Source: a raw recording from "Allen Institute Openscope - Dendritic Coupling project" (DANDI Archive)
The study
The authors use a dual-beam two-photon mesoscope to image two depths of a visual cortical area at once in awake, head-fixed mice free to run on a wheel. Mice were habituated to Gabor-patch sequences and natural movies, whose patterns were violated in later sessions.

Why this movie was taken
It is one unselected excerpt of many and may be uneventful. Male mouse, 92 days old (Rbp4-Cre;Camk2a-tTA;Ai93), posteromedial visual area; GCaMP6f in layer 5 pyramidal neurons, brighter when calcium rises with activity. Left: nominal depth 3 µm, aimed at apical dendrites. Right: 356 µm, aimed at cell bodies. Contrast is fixed separately for each panel (gamma 0.7); a bright cell can ghost at the same spot in the other panel. Motion-corrected and denoised by the authors; three 9.5 Hz frames averaged per movie frame (about 0.3 s), blurring fast events; 160 frames, 0 to 50.17 s. Scale not recorded; the picture may be rotated or mirrored. Gabor sequences run throughout (four 0.3 s images, then 0.3 s blank, every 1.5 s); pattern-violating sequences at 7.8–10.5 and 28.8–34.5 s. Running speed 0–1 cm/s.

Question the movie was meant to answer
How does activity in the two planes vary over time, and does its coupling depend on whether visual input matches predictions?

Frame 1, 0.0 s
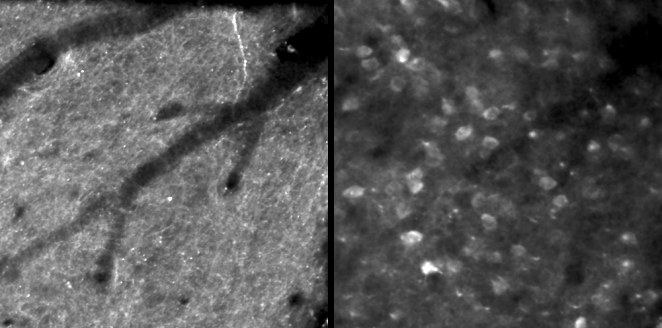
Layer 5 pyramidal neurons are the cortex's main output cells. Each sends an apical dendrite up to a branching tuft near the pia, where, in other work, feedback from higher areas arrives, while basal dendrites near the soma collect more local and feedforward input. Tuft and soma can be coupled by back-propagating spikes and dendritic calcium spikes; GCaMP6f reports the resulting calcium rises. The experiment asks whether that coupling shifts when a Gabor sequence breaks the pattern the mouse has learned.

At the start, the superficial plane holds a dense felt of fine GCaMP-filled processes, probably mostly tuft branches with some axons, too interwoven to assign to particular cells. One long, thin process stands out, either more active or simply better filled with indicator. Unlabelled blood vessels cross the felt and end in round dark spots where branches probably dive into cortex; overlying vessels probably also shade parts of the deeper plane.

In that plane, scattered somata show pale rings around darker nuclei, the usual sign of indicator kept to the cytoplasm in healthy cells. A few are much brighter, but a single frame cannot separate calcium from expression level. The mouse is nearly still and no violation has yet occurred, so this serves as a baseline.

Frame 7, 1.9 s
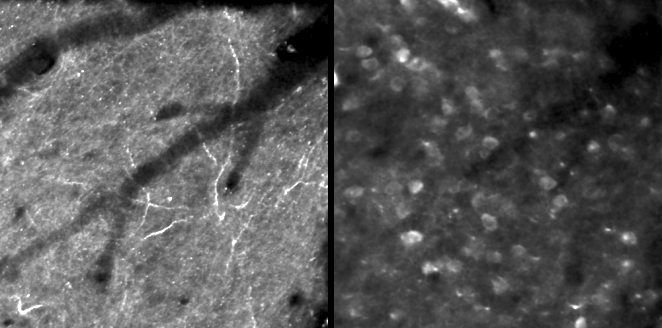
Individual layer 5 neurons are firing in brief, separate bouts, seen at different moments in the two planes. Several somata are caught mid-transient: two brighten further by 0.3 s and then fade over the next second or so, while others are already dimming from the start. That rapid rise and slower fall fits calcium from short spike bursts. Two other bright somata barely change, so their brightness more likely reflects expression or sustained calcium.

In the tuft plane, the long process seen at the start fades within about 0.6 s, so it was active rather than just well filled. A branch beside the upper vessel starts to light at 0.9 s and peaks at 1.3 s, and a soma cut by the upper edge of the deeper plane flares in the same two frames, a possible but unproven pairing. By 1.9 s, many separate branches light together, including one running close to that first process. Such near-synchrony probably reflects back-propagating spikes or dendritic calcium spikes invading whole tufts, of one or several neurons.

The somata do not flare as a population, but two more at the field edges jump by 1.9 s and a third, low in the plane, begins to rise. Any of these could be a parent, as could cells outside this plane. No violation has occurred, so expected sequences do not preclude widespread tuft activity.

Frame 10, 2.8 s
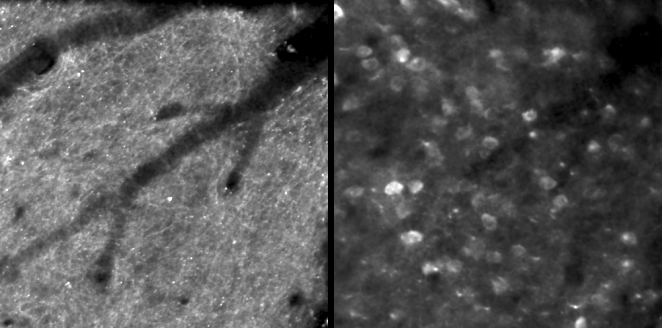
The tuft calcium event ends while a different set of layer 5 neurons becomes active at soma depth. Most lit branches strengthen slightly to 2.2 s, fade sharply by 2.5 s and merge back into the felt by 2.8 s. That quick fall fits thin dendrites, whose high surface-to-volume ratio lets pumps clear calcium fast. The hooked branch at the edge of the field was already fading at 2.2 s as others rose, so the burst probably involved more than one neuron or independently active branches.

At 2.5 s, one nearly invisible soma flares while its neighbour stays unchanged, marking firing specific to that cell; it has dimmed only slightly by 2.8 s. A cell group elsewhere also brightens at 2.5 s, and another soma follows at 2.8 s. Signals travel between soma and tuft in milliseconds, so this lag makes these somata unlikely sources of the tuft burst. The sequence is still expected, so this looks like ordinary, unsynchronised baseline activity.

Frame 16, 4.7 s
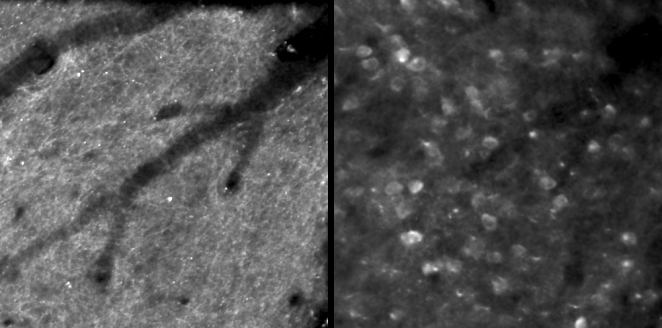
A compact set of tuft branches now has its own calcium event, this time with a possible partner below. Long, thin branches between the two large vessels appear at 3.2 s, peak together at 3.5 s, are reduced to faint beads by 3.8 s and merge into the felt by 4.1 s. Such clustering and shared timing suggest one neuron's tuft, invaded by back-propagating spikes or a dendritic calcium spike.

In the deeper plane, roughly beneath those branches, a diffuse patch also peaks at 3.5 s and fades more slowly. It is probably an out-of-focus soma or its dendrites; its blurred shape argues against a simple ghost, but one coincidence cannot prove a link. A compact spot nearby peaks later, at 3.8 s, perhaps an apical trunk cut in cross-section.

Meanwhile the somata active at 2.8 s quieten by about 3.5 s, and another branch fires alone at 4.1–4.4 s. Activity during expected sequences thus remains sparse and staggered.

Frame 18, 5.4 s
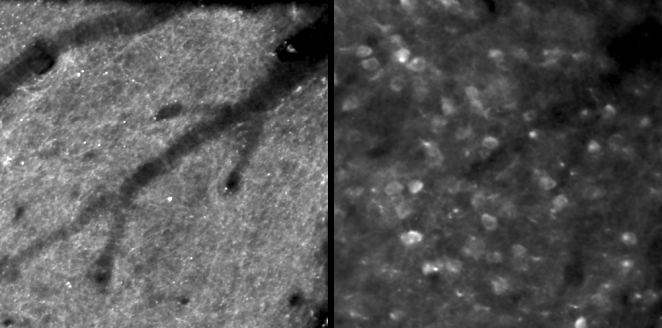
The layer 5 network is in a lull: neither plane has a broad calcium event, and the brightest somata hold nearly steady. Their unchanging signal again fits high expression or sustained calcium better than fresh bursts, although 0.3 s averaging could hide single spikes.

What activity there is stays small and local. A short process in the felt below the large vessel is faintly visible at 4.7–5.0 s and less distinct by 5.4 s, probably the tail of a weak calcium rise in one branch. By 5.4 s, a small cluster of bright points appears at the edge of the tuft plane, perhaps part of a branch or a few axonal boutons becoming active. In the deeper plane, a compact spot beside a soma also brightens slightly, possibly a trunk in cross-section. These two sites lie far apart, so their similar timing is no evidence of coupling.

Expected Gabors are still running, so the sequence does not drive a strong population response each cycle.

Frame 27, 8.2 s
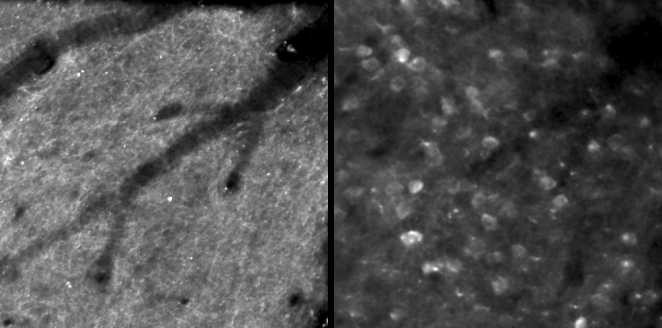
Layer 5 neurons end the lull, first with a few cells and then with another short tuft event, again while the Gabors are still expected. One soma low in the deeper plane brightens at 5.7 s and is mostly dim again by 6.6 s. At 6.3 s, thin branches light in well-separated groups, beside the upper vessel and across the far lower tuft plane. All have merged back into the felt by 6.9 s. Their spread suggests dendritic spikes or back-propagating spikes in several neurons, perhaps sharing an input, rather than one tuft.

At 6.3 s, a compact structure in the deeper plane also flares, then fades more slowly, to near baseline by 8.2 s. It is probably a small soma profile or a trunk in cross-section; the weaker spot at the same place in the tuft plane is probably its ghost. It does not underlie either branch group, so a direct link remains unproven.

The brightest soma rises at 7.3–7.6 s and then falls back, so its strong baseline is not purely expression, as earlier notes favoured; it also fires. One short branch lights at 7.6 s. The violating block has just begun at 8.2 s, and neither plane yet shows a broad response.

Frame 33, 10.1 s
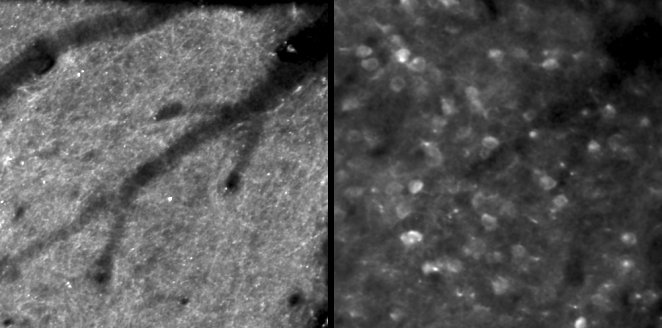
The layer 5 population does not respond as a whole to the violating sequences; one neuron produces the clearest event. A soma beside the shaded corner of the deeper plane begins to brighten at 8.5 s, peaks at 8.8 s, about 1 s into the block, and falls to near its starting level by 9.5 s. That rapid rise and slower decay fits a short spike burst. It brightens again, more weakly, by 10.1 s, with a stub of dendrite visible at its side.

The two rises are roughly one sequence apart, so the cell may be responding to a particular image, perhaps the unexpected one. Orientation tuning or spontaneous firing would explain two rises equally well, and other somata fired similarly before the block.

The tuft plane shows no burst accompanying the 8.8 s peak. Spikes may have failed to invade the tuft strongly, or its branches may lie outside the field or in the vessel's shadow, so this is not evidence of uncoupling.

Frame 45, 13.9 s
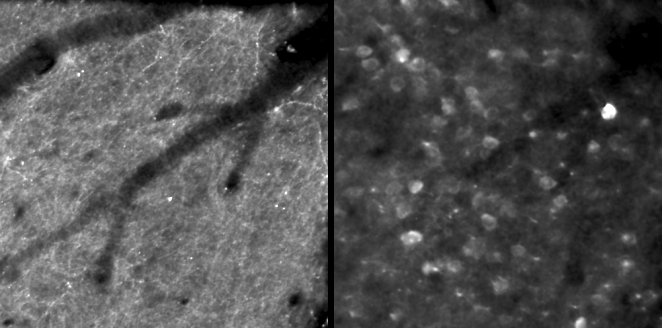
The strongest candidate so far for soma-tuft coupling appears about 3 s after expected sequences resumed. A layer 5 soma beside the deep shadow, dim through 12.9 s, brightens sharply by 13.3 s, peaks at 13.6 s and is only slightly lower by 13.9 s; a thin dendrite extends from it. Over the same frames, long tuft branches light between the large vessels and near the field edge, and they too peak at 13.6 s. Some overlie this soma, so back-propagating spikes or a dendritic calcium spike may link them.

By 13.9 s those branches have lost about half their signal while the soma has hardly dimmed, as expected if thin dendrites clear calcium faster. The tuft-plane spot directly above the soma is probably its ghost, but the long branches cannot be.

Parentage remains unproven. An earlier set of branches beside the vessel that dives near the field edge lights at 12.9 s with a different soma, and another soma flares at 13.3 s, so several cells are active within a second. A smaller edge burst at 11.0–11.4 s is followed by modest rises in two distant somata that peak at 11.7 s, too late to be its obvious source. Large events therefore don't require violation.

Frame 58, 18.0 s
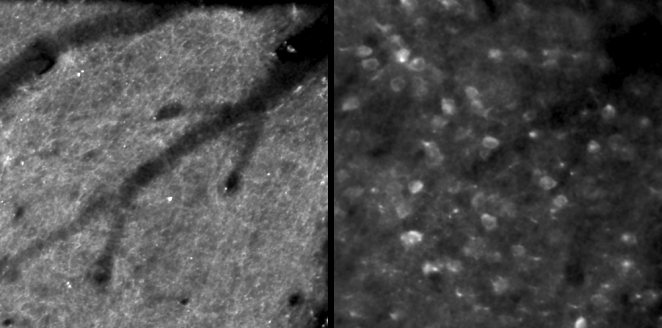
The strongest somatic event so far comes with no matching tuft event. The soma beside the deep shadow drops steeply by 14.5 s, and the tuft branches lit with it have merged into the felt.

Also by 14.5 s, a different layer 5 soma, in the upper middle of the deeper plane, has flared until its cytoplasmic ring is lost, with faint dendrites traceable around it. It stays at the display limit to about 15.1 s, is clearly lower at 15.8 s and keeps only a fraction of its rise by 16.7 s. The faint blob in the tuft plane directly above it is probably its ghost; being unsaturated, it peaks at 14.8 s and is already falling by 15.1 s, so the soma's apparent plateau is partly a display limit and the spike burst was probably short.

Apart from a few isolated beads, no branches light with it, perhaps because the cell's tuft lies outside this thin plane or spikes invaded it only weakly. In primary visual cortex, about 40% of layer 5 somatic calcium events weaken on the way to the tuft (PMC6974354).

Other somata follow one by one: one at 14.8 s, another at 15.8 s, then one at the field edge and one beside the first flaring cell at 16.4 s, with only short tuft segments lit. The population quietens by 17.4 s. Expected sequences still allow strong, cell-specific firing.

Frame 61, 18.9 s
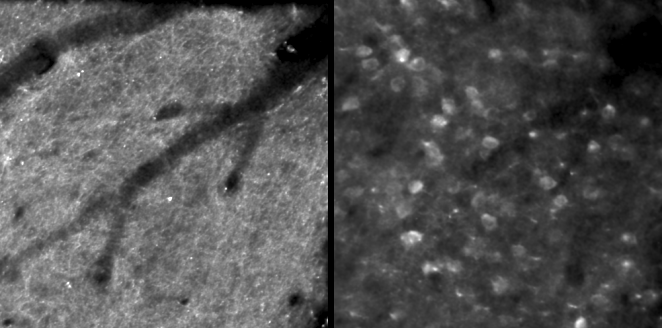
One layer 5 neuron ends the lull with an abrupt bout of firing, while the tuft plane stays quiet. Its soma, in the upper part of the deeper plane beside a steadily brighter neighbour, is faint through 18.6 s and flares by 18.9 s. That rise within about 0.3 s fits calcium entering during a short spike burst. The neighbour's near-constant signal makes a focus shift or shared neuropil input unlikely. A pair of somata nearby, with a bright process at one end, also looks slightly stronger by 18.9 s, but that change is too small to call firing.

No tuft branches light with the flare. Back-propagating spikes may have invaded the tuft only weakly, or its branches may lie outside this thin plane. Because the rise appears only in the last frame, any later tuft response is still unseen. Expected Gabors are still running, so this again looks like sparse, cell-specific firing, either spontaneous or tuned to one image.

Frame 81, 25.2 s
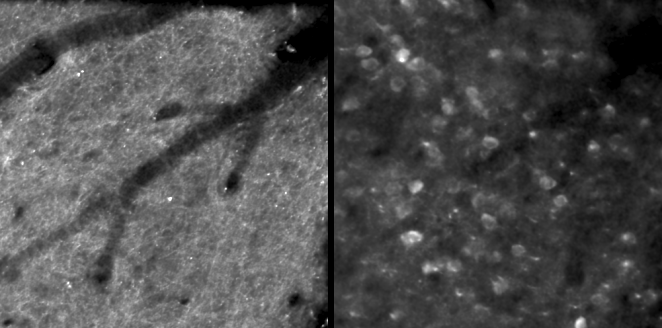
Layer 5 activity comes in three short episodes, with somata active in the first two and tuft branches dominating the last. The soma that fired at 18.9 s has lost most of its rise by 19.6 s. At 20.5 s three well-separated somata brighten together, and one long, thin tuft branch running below the upper vessel lights weakly with them, peaking at 20.8 s. They may share an input, or one of them may own the branch, but neither can be shown.

At 23.7 s a bright soma in the upper cluster flares until its ring is lost, with dendrites briefly visible around it, and has dropped by more than half by 24.3 s. The spot above it in the tuft plane is probably its ghost. A few beads at a far corner of the tuft plane light at 23.3–23.7 s, perhaps boutons of one axon.

The main tuft event follows: a forked, beaded branch and two nearly parallel branches near the field edge, with fainter segments below the vessel and near its upper end, appear faintly at 24.0 s, peak at 24.3 s and are almost lost by 24.9 s. No soma flares at 24.3 s. The 23.7 s soma lies across the field and peaked about 0.6 s earlier, far longer than a spike needs to reach the tuft, so it is an unlikely parent. In primary visual cortex almost every tuft event also appears at its soma (PMC6974354), so the parents probably lie outside this plane or under the shadow. Expected sequences are still running.

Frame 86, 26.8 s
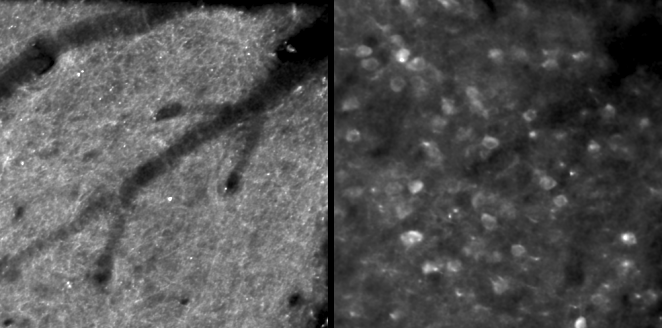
One layer 5 neuron near the edge of the deeper plane fires in two bouts while the tuft plane shows no matching event. Its soma flares at 25.9 s, declines through 26.2 and 26.5 s, then brightens again at 26.8 s, fitting two short spike bursts with partial calcium clearance between them. The steadier signal of the bright profile just below it argues against a focus shift. The rises are about 0.9 s apart, less than one 1.5 s sequence, so a single response per cycle to one image cannot explain both; spontaneous firing or responses to different images could.

By 26.8 s several other scattered somata also strengthen modestly, and a compact spot, perhaps a trunk in cross-section, brightens. This may be a weak shared input, but one frame cannot exclude chance overlap.

No long tuft branches light with either bout; only a few fine points appear below the upper vessel, perhaps axonal boutons. Expected sequences are still running.

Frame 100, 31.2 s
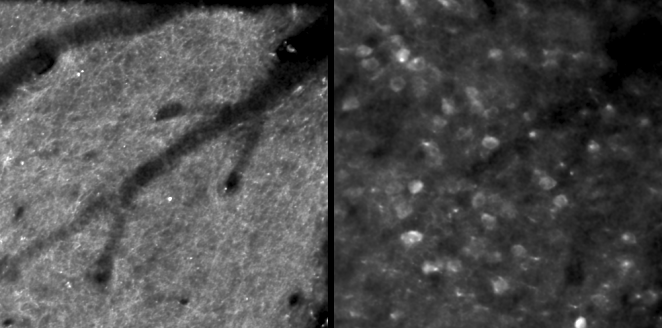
A large tuft event and an intense soma burst appear together about 1 s before the violating block, so violation did not start them. First, at 27.1–27.5 s, short forked branches light beside the lower vessel and toward the field edge. Then at 27.8–28.1 s, long branches across the lower half of the tuft plane light almost at once, spreading out from a common region near the field edge. In the same frames a bright layer 5 soma at that edge of the deeper plane flares to the display limit, and its basal or oblique dendrites become visible.

The tuft-plane blob directly above that soma is its probable ghost, but the long branches follow a different pattern from the deep dendrites, so they are real tuft signal. Radiating branches near the lit soma make this a strong soma-tuft pairing, fitting a burst with back-propagating or dendritic calcium spikes. It remains unproven, because a second soma farther from the edge also flares at 27.8 s. The branches are down to about a third by 28.4 s, while the edge soma takes several seconds to dim.

At 29.0 s, just after the block starts, one soma in the upper cluster fires and fine branches beside the lower vessel light, peaking at 29.3 s and fading by 30.0 s. At 30.9 s two separate somata fire briefly with no tuft branches. By 31.2 s neither plane shows a population-wide response, as in the first violating block.

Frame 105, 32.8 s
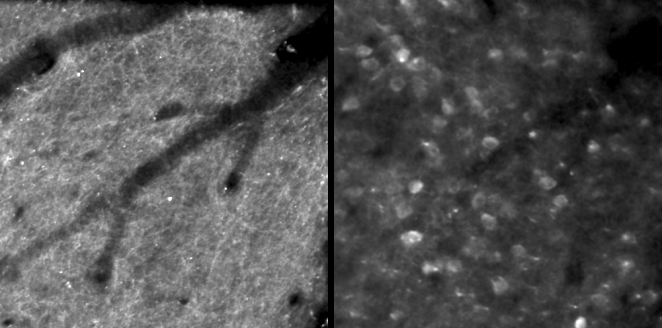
The layer 5 population stays quiet through about one full violating sequence, so the unexpected image evokes no visible population response here. The sampled somata hold nearly steady from 31.2 to 32.8 s, with no clear flare. Sparse firing of a few spikes could still be hidden by the averaging.

The tuft plane shows only weak, local calcium signals. A group of beads at one corner is lit from 31.2 s, strengthens together at 32.2 s and is nearly gone by 32.8 s. The same beads lit together at 14.2 and 23.3–23.7 s, so they probably belong to one axon or one dendritic branch. Around 32.2–32.5 s a faint, thin branch becomes traceable below the vessel that dives into cortex, and at 32.5 s short processes beneath the upper vessel light, then dim by 32.8 s. With no somatic partner, these could be local dendritic events, axonal activity or weak invasion by spikes from cells outside the deeper plane. They are smaller than the tuft bursts seen during expected sequences, so nothing here suggests that violation strengthens soma-tuft coupling, though one quiet cycle cannot rule it out.

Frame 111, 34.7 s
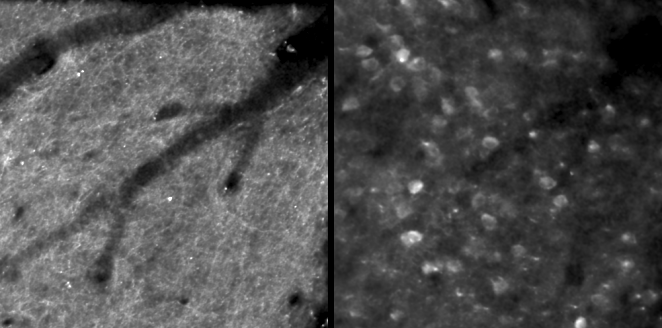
Layer 5 activity stays sparse to the end of the violating block, with a brief tuft signal and the firing of a few separate neurons. Thin, curved branches below the vessel that dives into cortex are faintly lit at 32.8 s, strengthen at 33.1 s and are largely lost in the felt by 33.4 s, as expected when thin dendrites clear calcium quickly. Two somata at the far edge of the deeper plane also brighten at 33.1 s and then decline, but they lie well away from those branches.

Another soma, closer to the position beneath the branches, begins to rise at 33.1 s, peaks at 33.4 s and falls back by about 34.1 s, fitting a short spike burst. Its onset shares a frame with the branches, and slower somatic calcium might explain its later peak, so pairing is possible but unproven. A steadily bright soma also rises slightly at 34.4–34.7 s.

The faint winding branch near that vessel persists throughout, so the earlier signal there may partly reflect steady indicator filling. By 34.7 s, just after expected Gabors should resume, neither plane shows a broad response.

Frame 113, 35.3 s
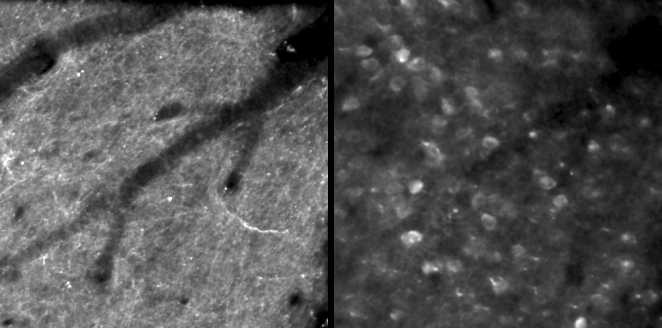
Layer 5 tufts produce a sudden, widespread calcium event less than 1 s after expected Gabors resume. Little changes through 35.0 s. By 35.3 s the winding branch beside the diving vessel has flared along much of its length, while separate fine branches light at the opposite edge, beside the lower vessel and along a beaded process farther out. The winding branch was already faintly traceable, probably from resting indicator, but this jump reports real calcium entry. Its long, continuous signal fits a dendritic spike or a back-propagating spike better than input to a few spines. The scattered sites probably belong to several neurons.

In the deeper plane, three somata, one upper, one central and one low, begin to brighten in the same frame. None lies beneath the winding branch; the faint curved line there has the branch's own shape and is probably its ghost. Any of the three might supply some lit branches, but parentage is unproven. The timing could reflect the return of the expected pattern, though similar tuft bursts occurred well away from any transition.

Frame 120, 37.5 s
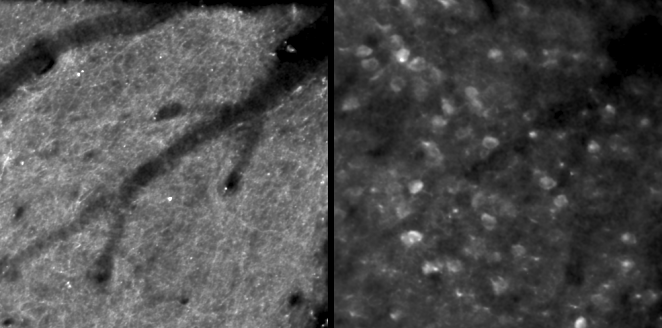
The tuft-wide calcium event peaks and collapses, then a different set of layer 5 branches becomes active about 1.2 s later. At 35.7 s, the winding branch, the edge branches and long segments between the vessels are lit together, and the same three scattered somata also peak. This is suggestive timing, but their parentage remains unproven. By 36.0 s most branches are down to about a quarter and those somata have dimmed, consistent with rapid calcium clearance after a brief spike burst. The winding branch falls in step with the others, to under a tenth of its rise by 36.6 s, and then looks about as faint as before the burst, so its resting visibility probably reflects indicator filling.

The second set, a forked branch beside the lower vessel, short branches below it and an edge process, appears by 36.6 s, peaks at 36.9 s and has largely faded by 37.5 s. Their shared time course suggests one tuft or a shared input. In the deeper plane a soma in the upper middle flares at 36.9 s, and a spray of processes lights low in the plane, probably dendrites of a cell just out of focus; either could be a partner. A compact deep spot, possibly a trunk in cross-section, is already lit at 36.3 s, so it leads the branches. Both events occur during expected Gabors, again showing that violation is not required.

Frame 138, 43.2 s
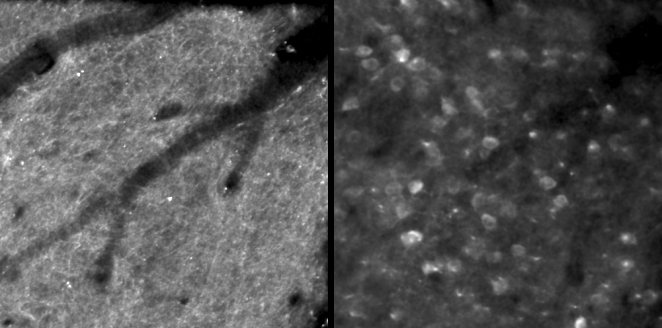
Layer 5 activity falls into another lull as expected Gabors continue, broken by one small mixed event and one brief local tuft signal. A compact soma profile flares alone at 38.5 s, and the last trace of the 35.7 s burst leaves the winding branch by about 39 s.

At 41.3–41.7 s, short tuft branches near one edge and a faint one below the large vessel light weakly, while several somata rise, most clearly one in the upper middle of the deeper plane and, more modestly, a dim soma beside a steadily bright neighbour. Shared input could explain this timing, but nothing ties any branch to a soma.

A short process at the corner of the tuft plane lights from 41.3 s, dips at 42.0 s, peaks at 42.3–42.6 s and is mostly gone by 43.2 s, fitting two brief calcium rises. A compact deep spot, the one already seen at 36.3–36.9 s and perhaps a trunk, peaks at 42.0 s, before the process's main rise and far from it, so the two are probably unrelated. Neither plane shows a population response to each sequence.

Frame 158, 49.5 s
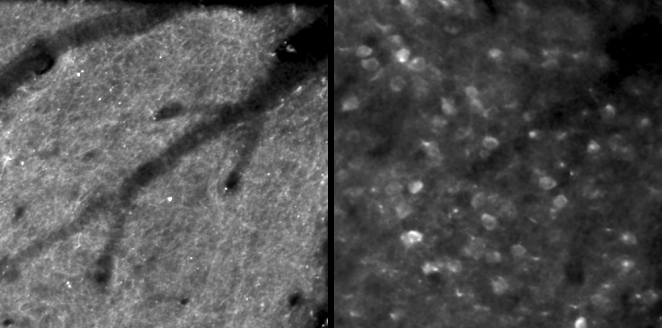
One layer 5 neuron at the edge of the deeper plane fires an intense burst, probably many spikes. Its soma, dim through 44.5 s, begins to brighten at 44.8 s and is saturated from 45.1 to 45.8 s, and calcium also fills thin dendrites around it, probably basal or oblique branches. The signal is much lower by 46.4 s and near its starting level by 49.5 s, as the soma clears its calcium slowly. The tuft-plane blob directly above is probably its ghost, but a short process beyond the upper vessel lights in the same frame as the soma, peaks at 45.1 s, and lies away from the soma's position. It could be a tuft branch of this cell, though parentage is unproven.

At 47.3 s, scattered tuft branches on both sides of the large vessel light, then fade by 48.0 s. Several scattered somata rise modestly with them and two are brightest at 47.6 s, so this is a weak two-plane event rather than a tuft event alone. At 48.3–48.6 s a different edge branch and a few others light while two distant somata brighten, one of them peaking at 48.9 s as a third joins; all are largely over by 49.5 s. Expected Gabors accompany both kinds of event, so this excerpt shows no clear dependence of coupling on violation.

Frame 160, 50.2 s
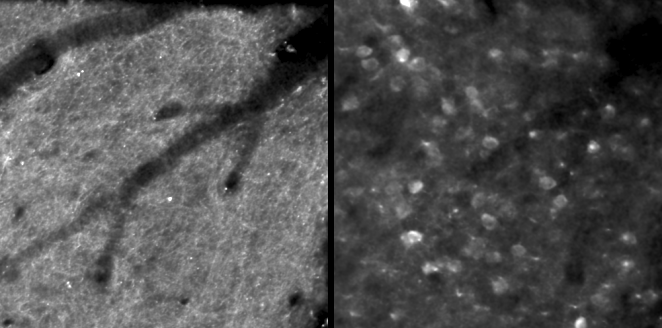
One layer 5 neuron at the upper edge of the deeper plane starts a firing bout as the excerpt ends, while the rest of the sampled network stays quiet. Its partly visible soma brightens by 49.9 s and further by 50.2 s, a stepwise rise that fits calcium building up over several spikes. Another soma, toward the shaded side, brightens slightly by 50.2 s, perhaps from a few spikes. Their neighbours hold steady, which argues against a focus shift or shared neuropil input.

No tuft branch lights with the edge cell. Its tuft may lie outside the sampled field, or spikes may have invaded it only weakly, and any later response falls after the recording. This is another soma-dominated event during expected Gabors. Single events often appear in one plane only, yet across the excerpt the amount of activity in the two planes rises and falls together more than chance predicts. With only two violating blocks and no soma traced to its tuft, the excerpt cannot settle whether prediction changes their coupling.

